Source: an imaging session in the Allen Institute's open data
# Somatostatin cells that take turns: one group for the scene, another for the gaps

Somatostatin (Sst) neurons are often treated as a single brake on the cortex, pressed harder as the visual input grows. In the primary visual cortex of this mouse, 20 of 28 Sst cells roughly fitted that description. They were quiet on a grey screen, answered flashed pictures modestly, and gave about five times more signal during a film. Four of their neighbours did the reverse. They were active on grey, were briefly shut off by each picture, and were nearly silent through most of the film. Four more favoured a single picture, two of them very strongly.

The majority held a surprise of its own. When the picture changed, these cells responded more strongly to its second showing than to its first, after the moment at which the mouse had to detect it. They kept doing so after the mouse had given up the task.

## The circuit and the experiment

Other work has established the outline of the circuit. Sst cells in the upper cortical layers collect excitation from nearby pyramidal neurons and return inhibition, largely to their dendrites. The excitatory synapses onto Sst cells strengthen during a train of spikes, so this inhibition arrives with a delay (Stachniak et al., 2023). Sst cells and a second inhibitory class, VIP cells, inhibit each other. Sst cells generally favour strong stimuli and VIP cells weak ones (Millman et al., 2020).

The mouse was a seven-month-old female whose Sst cells made the calcium indicator GCaMP6f. Three planes, 75, 150 and 225 micrometres deep, were imaged about 11 times a second. Of 34 apparent cells, six were faint copies of a cell in another plane, leaving 28. Signals are given as percent above resting fluorescence, and even a quiet cell reads a few percent. The focus appears to have drifted, since some cells dimmed to a third of their resting brightness over the session while others brightened threefold.

For an hour, one of eight natural pictures flashed for a quarter of a second every three quarters of a second. It repeated several times and then changed, and licking after a change earned water. Two hundred flashes were omitted. The pictures were very familiar, having been seen in 68 earlier sessions. Five minutes of grey screen preceded and followed the task, and ten showings of a 30-second film ended the session.

The mouse caught 60 of 116 changes in the first 40 minutes, with a median delay of 0.46 seconds, and also licked often between changes. Then she quit, catching none of the remaining 116. She ran during only 8% of the task. The same cells could therefore be compared in a working and an idle animal.

The three groups below are descriptions of activity in this one session. They are not proven cell types.

## The familiar pictures use a small part of the majority's range

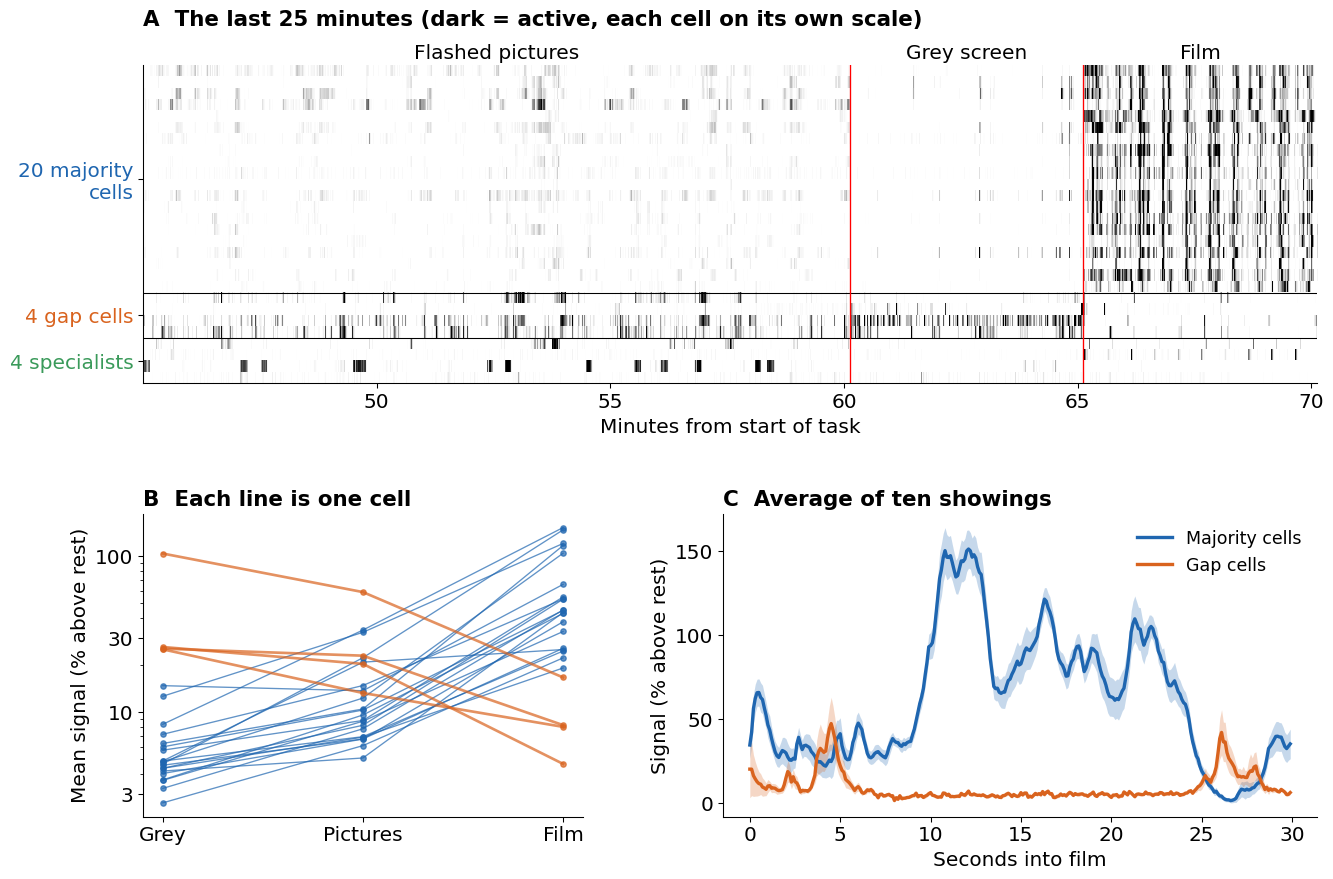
The 20 majority cells averaged 6% above rest on grey, 13% during the flashed pictures and 62% during the film (panels A and B). Every one was more active in the film than in the task, by a median factor of 4.5. The typical cell peaked at 186% at its best moment in the film, against 28% for its best picture. From the task alone, many of these cells would have seemed feeble.

The film responses were repeatable, with a median correlation of 0.67 between showings for single cells. They were also partly shared. One common time course, high from about the tenth to the twenty-fourth second, accounted for 55% of the variation in the cells' average responses (panel C).

The mouse ran more during the film and her pupil was wider, but this explains little of the difference. With the mouse still and the pupil in the same size range, the cells averaged 11% on grey, 14% with pictures and 57% with the film. The film comparison rests on about a minute of such stillness.

One possible mechanism is the synapse that feeds these cells. An input that strengthens with continued firing should favour seconds of moving imagery over brief flashes. The indicator also accumulates during sustained activity, so the ratio of signals is not a ratio of spikes. And because the film differed from the pictures in motion, duration and familiarity, this session cannot say which mattered most.

## Four cells work in the gaps

The four gap cells ranked the conditions in the opposite order: 45% on grey, 29% with pictures and 9% during the film. One very active cell lifts these averages. All four were least active in the film, but only two clearly averaged more on grey than with pictures, which themselves left the screen grey two-thirds of the time. At least one gap cell lay at each depth. During the film they became active mainly in two lulls of the majority, around the fourth and twenty-sixth seconds. For three of them, at least 97% of detected film activity fell in the half of the time when the majority was quieter.

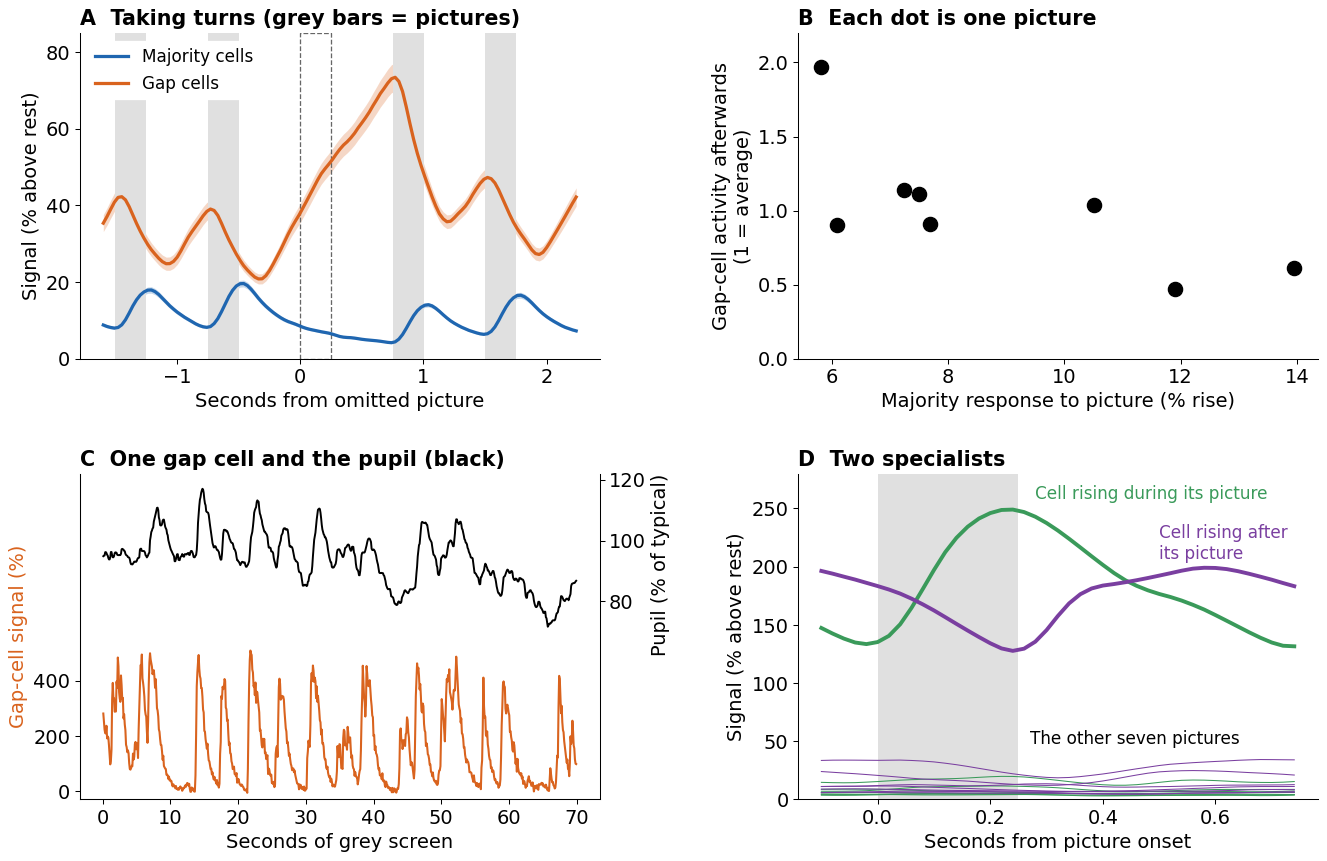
The same alternation ran through the task at a faster pace (panel A). After each picture appeared, the gap cells' signal fell by 42–53%. It reached bottom about 0.4 seconds after onset and climbed until the next picture cut it off. The fall was present before any correction for background fluorescence, and sideways movement of the brain in time with the flashes was negligible.

When a picture was omitted, the majority simply faded, and none of the 20 showed an omission response. The gap cells kept climbing, to 1.8–4.4 times their level in an ordinary gap.

This looks like a signal that something expected is missing, but a plainer reading fits much of it. Three of the cells had reached more than half of their omission level before the picture was even due, although the fourth did most of its climbing afterwards. All four were also active during the opening minutes of grey screen, when no picture was due at all. They seem to fire whenever visual suppression lifts. In omissions, however, two reached about twice their level on prolonged grey, so a rebound or a true omission signal may add to this release.

Ramping between familiar pictures and through omissions is the known signature of VIP cells in this task (Garrett et al., 2020). Here it appears in one in seven cells labelled as Sst.

The obvious guess is that the majority inhibits the gap cells, and the evidence is mixed. Pictures that drove the majority harder tended to leave the gap cells quieter afterwards (panel B; correlation −0.70, borderline with only eight pictures). But among repeats of one picture, an unusually large majority response was not followed by deeper suppression. That correlation was −0.02 once arousal and movement were allowed for. The two groups may instead receive opposite effects from a common visual source, or these 20 cells may be too small a sample of the inhibition that a gap cell receives.

## One gap cell tracks arousal until vision overrides it

On the grey screen, with the mouse still, the most active gap cell produced large bursts every few seconds, typically together with a small widening of the pupil (panel C). Its activity correlated with the speed of dilation at 0.67, where time-shifted comparisons stayed within about 0.13 of zero. Pupil width peaked about 0.9 seconds after the activity. The relation was also present in the grey period an hour earlier (0.59). A second gap cell showed a weaker version (0.31), and the other two showed almost none after the task.

Arousal alone was not enough to drive this cell. At similar pupil sizes in the still mouse, it averaged 112% during the last 20 minutes of pictures, 226% on the grey screen that followed and 7% during the film. One picture was an exception to the suppression. The cell surged after each of its flashes and averaged 187% while it repeated, against 27–87% for the other seven.

Rapid dilations are known to accompany bursts in the cortex's noradrenaline fibres (Reimer et al., 2016). A reasonable guess is that this cell is excited by such an arousal input and overruled by visually driven inhibition. Its targets would then be inhibited most when the animal stirs and there is little to see.

This cell's signal on grey rose from 57% before the task to 150% after it, while another gap cell's fell from 48% to 5%. Much of that is probably the drifting focus, because the first cell's resting brightness doubled and the second's fell to a third.

## The majority responds more to the second showing than the first

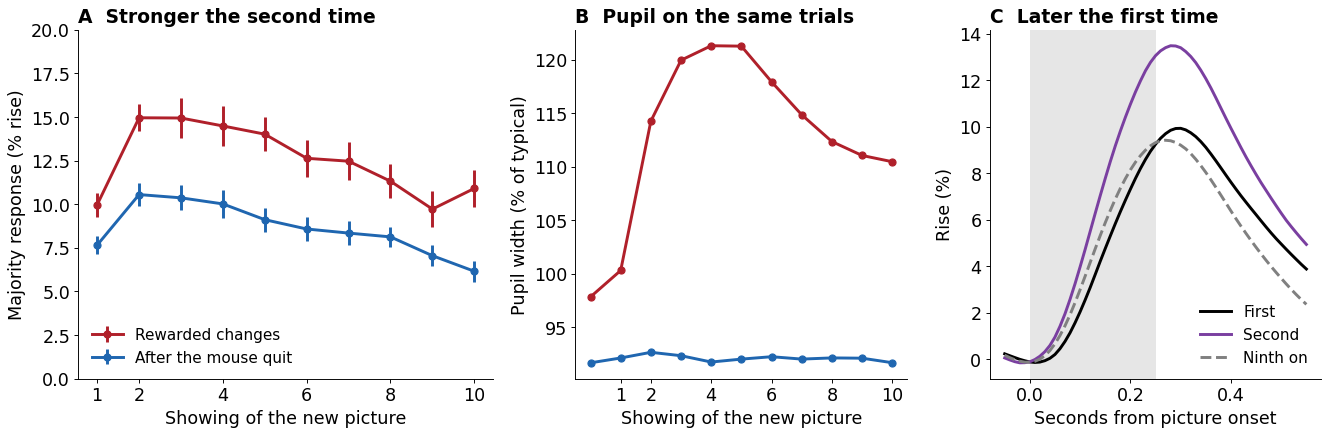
A simple adapting neuron responds most to a new picture and less to each repeat. The majority cells rose first and declined afterwards. Across 237 changes, their response to the second showing was 38% larger than to the first (95% interval 27–49%). It stayed high through the fourth showing and sank back over about six seconds (panel A). The first showing was itself about 30% stronger than the last showing of the old picture. Late repeats as a whole came closer to it (panel C), partly because many fell when the mouse was more aroused.

Eighteen of the 20 cells favoured the second showing over the first, 13 of them significantly, and one clearly did the opposite. The first response was also slower. It reached half height at 154 milliseconds, against 136 for the second (panel C), a delay of 18 milliseconds (interval 12–23) that is visible only in averages.

Reward is the natural suspect, since a caught change brings water, licking and a 23% widening of the pupil. The idle final 20 minutes test this. Changes then brought no water, almost no licking and less than 1% change in the pupil (panel B), yet the second response still exceeded the first by 34%. Sham changes, in which the picture stayed the same, produced no comparable rise.

Two results temper the finding. Calcium left from one flash can make the indicator more sensitive to the next, and among flashes that started from similar levels the increase shrank to 24% (interval 16–34%). Also, the faint glow of labelled fibres around the cells responded strongly to the first showing and showed little or no further increase (5%). The build-up therefore cannot be contamination from that glow, but it may not be shared by all the Sst cells that send fibres through these layers.

Both strengthening and weakening Sst responses are known during sustained gratings, where only about a third of cells strengthened (Heintz et al., 2022). Here most cells did both in sequence. A plausible account is that a new picture recruits a fresh set of pyramidal cells, whose synapses onto Sst cells start weak and are primed by the first flash. Adaptation of those pyramidal cells would then produce the slow decline. Priming would have to survive half a second of grey, and brief inhibition from VIP cells at the change is an alternative. In either case, these cells peak only after the mouse has usually made her decision. They seem better placed to damp a repeated picture than to announce a new one.

## A few dozen inhibitory cells identify the picture

Sst cells pool many inputs, yet these were far from indifferent to content. All 28 distinguished among the pictures better than chance. The typical majority cell responded to three of the eight at more than half its best strength. Different cells liked different pictures, with a median correlation of only 0.19 between their preferences, although near neighbours were slightly more alike.

Two specialists were much sharper (panel D of the second figure). One reached 241% for its picture and no more than 18% for any other. It passed a level of 60% on 99.8% of that picture's flashes and on about 1% of other repeated flashes, and the film did not drive it. The other was selective for a different picture's disappearance. It rose just after each flash ended, reaching 195% against at most 32% for the rest. It also fired at one moment of the film, about seven seconds in, on all ten showings, averaging about 340%. The remaining two specialists were much weaker and faded during the session. Such selectivity suggests that some labelled cells are dominated by a few similarly tuned inputs.

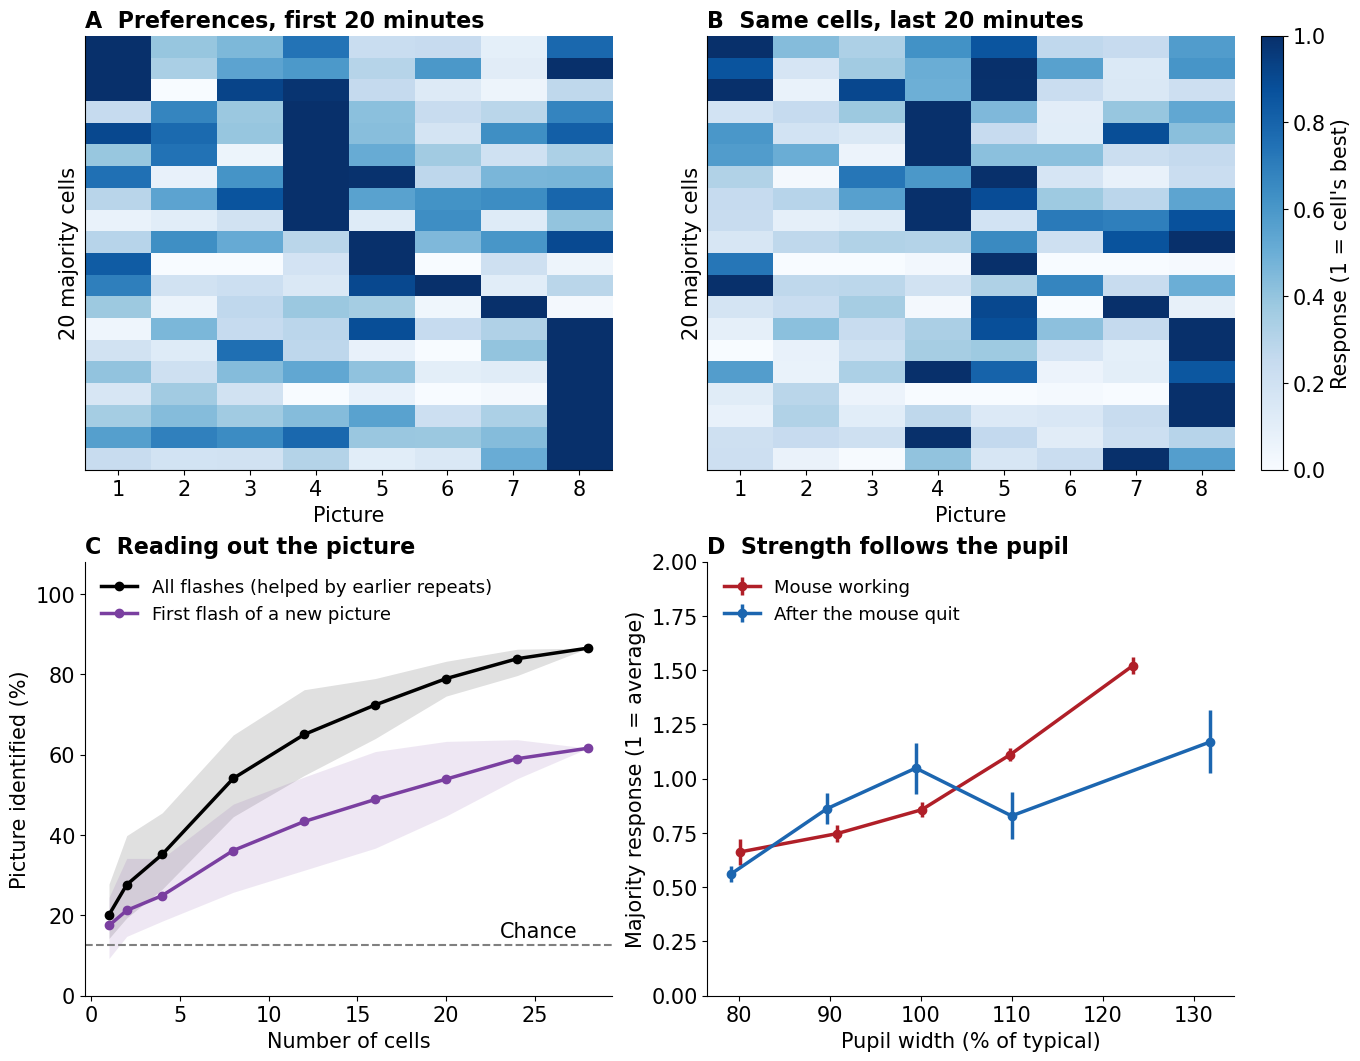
A linear readout, tested on stretches of the session it had not seen, named the picture on 86% of flashes using all 28 cells. Chance was 12.5%, and pupil, gaze, running and licking together did no better than chance. On average one cell gave 20%, four gave 35%, eight gave 54% and sixteen gave 72% (panel C). The 20 majority cells alone gave 77%, so the specialists were not essential. These scores benefit from earlier repeats of the same picture, because the signal just before a flash already gave 75%. The first flash after a change has no such help and gave 62%, a fairer measure of what one glimpse conveys.

Preferences mostly lasted the hour (panels A and B). For majority cells, the median correlation between the first and last 20 minutes was 0.75, somewhat below the 0.88 found between randomly interleaved samples. Thirteen of the 20 kept the same favourite, about as many as sampling noise alone would allow. A readout trained early scored 70% late, compared with 88% when trained late. The pattern thus shifted modestly, perhaps because the focus drifted, arousal fell and the eye's resting position moved.

## Response strength follows arousal more than the task

The majority's response to well-repeated pictures fell by a third between the first and last 20 minutes. This looks like habituation, but the pupil narrowed by 17% over the same period. Responses were 2.6 times larger in the widest fifth of pupil sizes than in the narrowest, and all 20 cells changed in that direction. A nearly twofold difference remained without running or licking. Once pupil size and picture were allowed for, the decline was 15% per hour, with an interval from a 47% fall to a 19% rise. Arousal can thus account for much of the decline, though some habituation remains possible.

Responses grew with the pupil in both working and idle periods, less regularly in the idle one (panel D). Picture identification was unchanged by quitting, at 86% before and 85% after. Running is known to increase the visual responses of Sst cells (Pakan et al., 2016), and here a similar increase accompanied arousal in a stationary mouse. It could come from neuromodulators acting on the Sst cells, or from stronger responses in the pyramidal cells that feed them.

The cells gave no clear sign of the decision itself. In her first 37 minutes, the mouse caught 42 of 46 changes to her four best pictures and only 15 of 50 to the other four, and this bias was unrelated to how strongly each picture drove the majority. Early responses did separate caught from missed changes, scoring 0.70 on a scale where 0.5 is chance. But activity before the change already scored about 0.6, and the score fell to 0.47 once picture, pupil and time in the session were allowed for. With 96 trials, a small decision signal could have been missed.

## What this suggests about the circuit

In this patch of cortex, Sst activity passed between cells as the scene came and went. A large group followed visual drive, grew with arousal and built up over the first repeats of a picture. A small group filled the intervals. An average over all Sst cells would have partly cancelled the two.

The identity of the minority cells is the main open question. Molecular subtypes of inhibitory neurons differ in how they follow brain state (Bugeon et al., 2022), so the gap cells could be a distinct Sst subtype. This mouse line also labels some fast-spiking parvalbumin cells, though only about 3% of labelled cells in the upper layers of visual cortex (Hu et al., 2013). Neither molecular identity nor connections were measured here, and four cells in one mouse give only a rough idea of how common they are. If the two groups contact different targets, each switch between scene and blank would change where in the circuit inhibition falls.

